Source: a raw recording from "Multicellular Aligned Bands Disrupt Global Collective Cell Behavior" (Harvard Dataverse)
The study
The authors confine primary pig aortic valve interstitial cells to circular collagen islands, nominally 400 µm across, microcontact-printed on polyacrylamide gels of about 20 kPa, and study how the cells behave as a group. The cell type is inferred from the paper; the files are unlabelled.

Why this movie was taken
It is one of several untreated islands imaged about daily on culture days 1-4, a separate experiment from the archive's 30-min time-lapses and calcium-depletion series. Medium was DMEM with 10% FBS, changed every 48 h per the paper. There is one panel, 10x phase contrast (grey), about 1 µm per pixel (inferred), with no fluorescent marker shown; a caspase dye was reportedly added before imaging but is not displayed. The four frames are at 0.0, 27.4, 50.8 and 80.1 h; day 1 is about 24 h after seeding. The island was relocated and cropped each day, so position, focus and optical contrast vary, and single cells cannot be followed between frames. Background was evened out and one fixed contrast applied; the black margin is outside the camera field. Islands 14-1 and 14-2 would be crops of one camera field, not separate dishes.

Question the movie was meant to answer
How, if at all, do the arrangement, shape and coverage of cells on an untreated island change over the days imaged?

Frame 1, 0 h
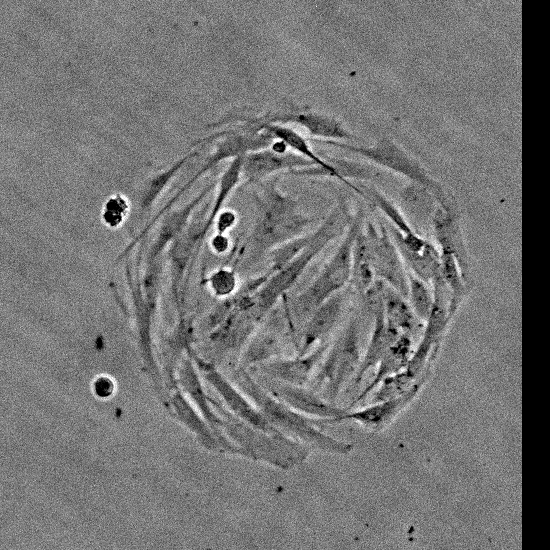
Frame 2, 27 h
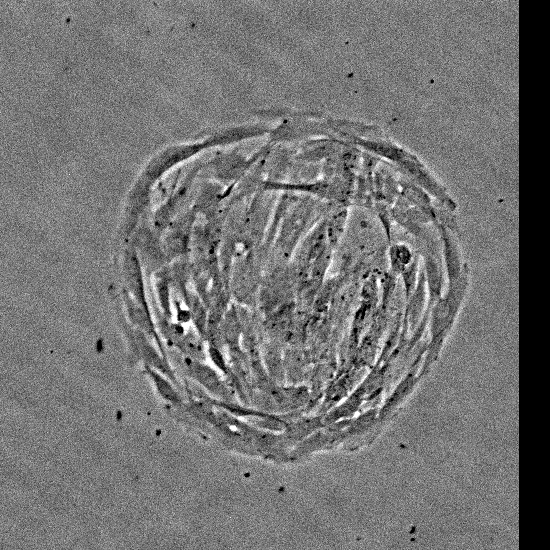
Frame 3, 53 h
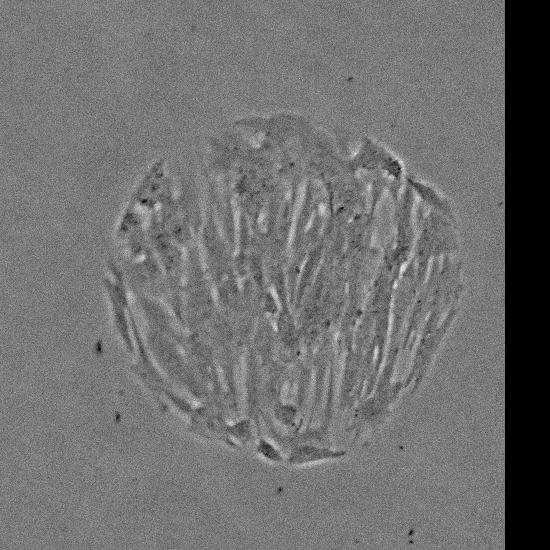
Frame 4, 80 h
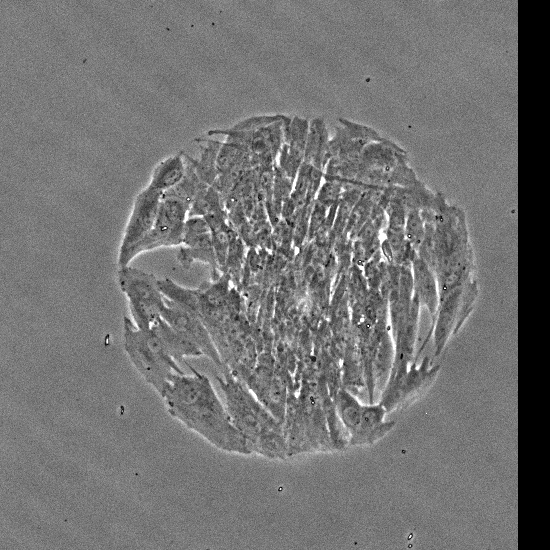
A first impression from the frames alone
The collective swaps boundary-following order for one common axis within a day. At 27 h long cells wrap the rim in nested arcs around a loosely ordered, partly crosswise interior. At the next frame (50.8 h by the background, labelled 53 h) near-parallel spindles run top to bottom across almost the whole disc. The earlier measurement at mid-radius agrees: boundary-following order fell from 0.40 to 0.10 and axis alignment rose from 0.13 to 0.44. A circular boundary supplies no preferred axis, so the cells must have chosen one. The interior's mean axis had already swung toward this direction at 27 h, so an interior seed may have grown outward and overridden the rim. That is inference. Crowding, a shift in contractility and matrix alignment could all drive it.

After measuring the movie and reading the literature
Cell patches trade rim-hugging for one shared axis
Between the second and third imaging days, on all four round patches examined, valve cells that had curved along the edge at two opposite ends gave way to cells lined up with the direction already present in the middle of the patch; what drives this was not tested.

What drives this change, and whether single cells turned or were replaced, cannot be tested here: there are no force, density, matrix or tracking data, and frames are a day apart.

What is seen is firm. At mid-radius of this island, order along one axis rises from 0.36 to 0.81 between 27 and 51 h and edge-following falls from 0.57 to 0.05. The day-3 picture is softer, but blurring and fading the day-2 picture to match does not create the change, nor does misplacing the island outline. Debris shows the dish turned by 0.2 degrees. The same change occurs in 4 of 4 islands, along four different axes, though more modestly in the two that were already largely aligned at 27 h.

The first reader's account needs narrowing. The interior was already well aligned at 27 h (0.75), and the whole disc does not swap. On the flanks, following the edge and following the axis are nearly the same, and little changes. The event is at two polar caps, where the axial share at mid-radius rises from 0.29 to 0.76. The outermost rim is only partly overridden. Nor was the axis chosen in this interval: in 4 of 4 islands the 27 h interior axis lies within 16 degrees of the 51 h axis, and the mid-zone axis at 0 h is already within 17 degrees. Rotation between visits is unverified in two islands.

A round edge selects no axis, but elongated cells that follow a circle must carry two misfit points, and the line joining them is an axis. This is the known state of spindle cells in discs, and 4 of 4 islands show it at 27 h. By 51 h the points have moved to or beyond the rim. The hold of the edge has probably weakened too, but this is only moderately supported. Synthetic edge-bound discs with added disorder reach similarly low rim order, though only with much lower axial order than the real islands show; two islands are marginal.

Partial layering remains possible, since crossing streaks are visible at 27 h. Contraction at band ends, crowding and matrix alignment cannot be separated. Gaps at 80 h lie near band ends in two islands but on the flank in this one.

The source paper could not be opened; its title says aligned bands disrupt global collective behaviour, which is this phenomenon in essence. The nearest paper opened reports contractility-dependent loss of circumferential order within a day in rat fibroblast discs, ending radially. What may remain is the polar location and the axis being readable a day ahead.

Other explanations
1. Contractility: band ends pull the polar edge. For: by 80 h gaps or retracted edges lie near band ends in 28-1 and 9-1; in 14-2 the large gap is on the flank, which counts against. Untested by force. About 40% as main driver.
2. Crowding and steric alignment. For: sheets look denser by day 3-4 by eye. Not counted. About 30%; may act with 1.
3. Matrix alignment by cells. Untestable here. About 15%.
4. Layering: axial cells already lay beneath rim-parallel cells at 27 h. For: crossing streaks in the upper mid zone of 14-2; in 28-1 and 19-2 the mid-radius poles were already 0.49 and 0.63 axial. Against: 0.29 and 0.25 in 14-2 and 9-1, about chance, and only 0.10-0.11 at the polar rim in 4 of 4. Needs actin or confocal imaging. About 20% as a contribution.
5. Focus or contrast artefact: rejected by degradation. Below 3%.
6. Rotation or wrong island: excluded in 14-2 by 11 matched points, supported in 9-1 by 6, open in 28-1 and 19-2. It cannot produce the rise in S or fall in C, only spoil the axis match.
7. Disorder alone within an anchored disc: can lower rim C but also lowers S, which rose. About 10%.
8. All-round radial alignment: rejected, since flanks stay tangential.

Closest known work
Nearest opened: PMC8478414. Rat embryonic fibroblasts on 344 µm discs go from circumferential at 24 h to radial at the boundary at 48 h, depending on contractility and cell-cell adhesion; 3T3 cells stay circumferential. Same: edge-following lost within a day on a disc. Different: radial at the boundary on rigid substrate, not one common axis; on soft 5 kPa posts cells polarise and condense. Left as new relative to it: one shared axis, change limited to two poles, axis readable a day earlier.

PMC8767198 (opened): reviews Duclos et al. 2017 (not opened): spindle cells in a disc hold two +1/2 defects, energy minimum near 0.669 R. Same: the 27 h state. Different: tangential anchoring fixed.

PMC10334361 (source; could not be opened): same islands and, by title, the same phenomenon; quantification unknown.

PMC5789434 (opened): theory; confinement-imposed defects gather near the boundary, leaving a uniform centre. Not cells.

PMC13594122 (opened, passages): myoblast order rises while matrix orientation comes to match cells; supports the matrix rival, no disc-edge switch in the passages read.

PMC13274700 (opened, passages): fibroblast sheets contract along their axis on detachment; a different event.

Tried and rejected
Automatic masks swallowed debris and image margins, so circles were fitted by hand and tested for placement error. Blur, noise and contrast rejected. Rotation rejected for 14-2, supported for 9-1 on few points, unusable for 28-1 and 19-2. The first argument that fixed anchoring is excluded by ideal values was weakened by synthetic discs with disorder, which reach similar rim C but not similar S. Radial alignment rejected. The defect map is noisy in 9-1 at 0 h and in several islands at 80 h, so only frames 2-3 and winding are relied on. Pure noise in the small inner zone gives S 0.30, so inner-zone S is biased upward. Source text not reachable; searches exhausted.

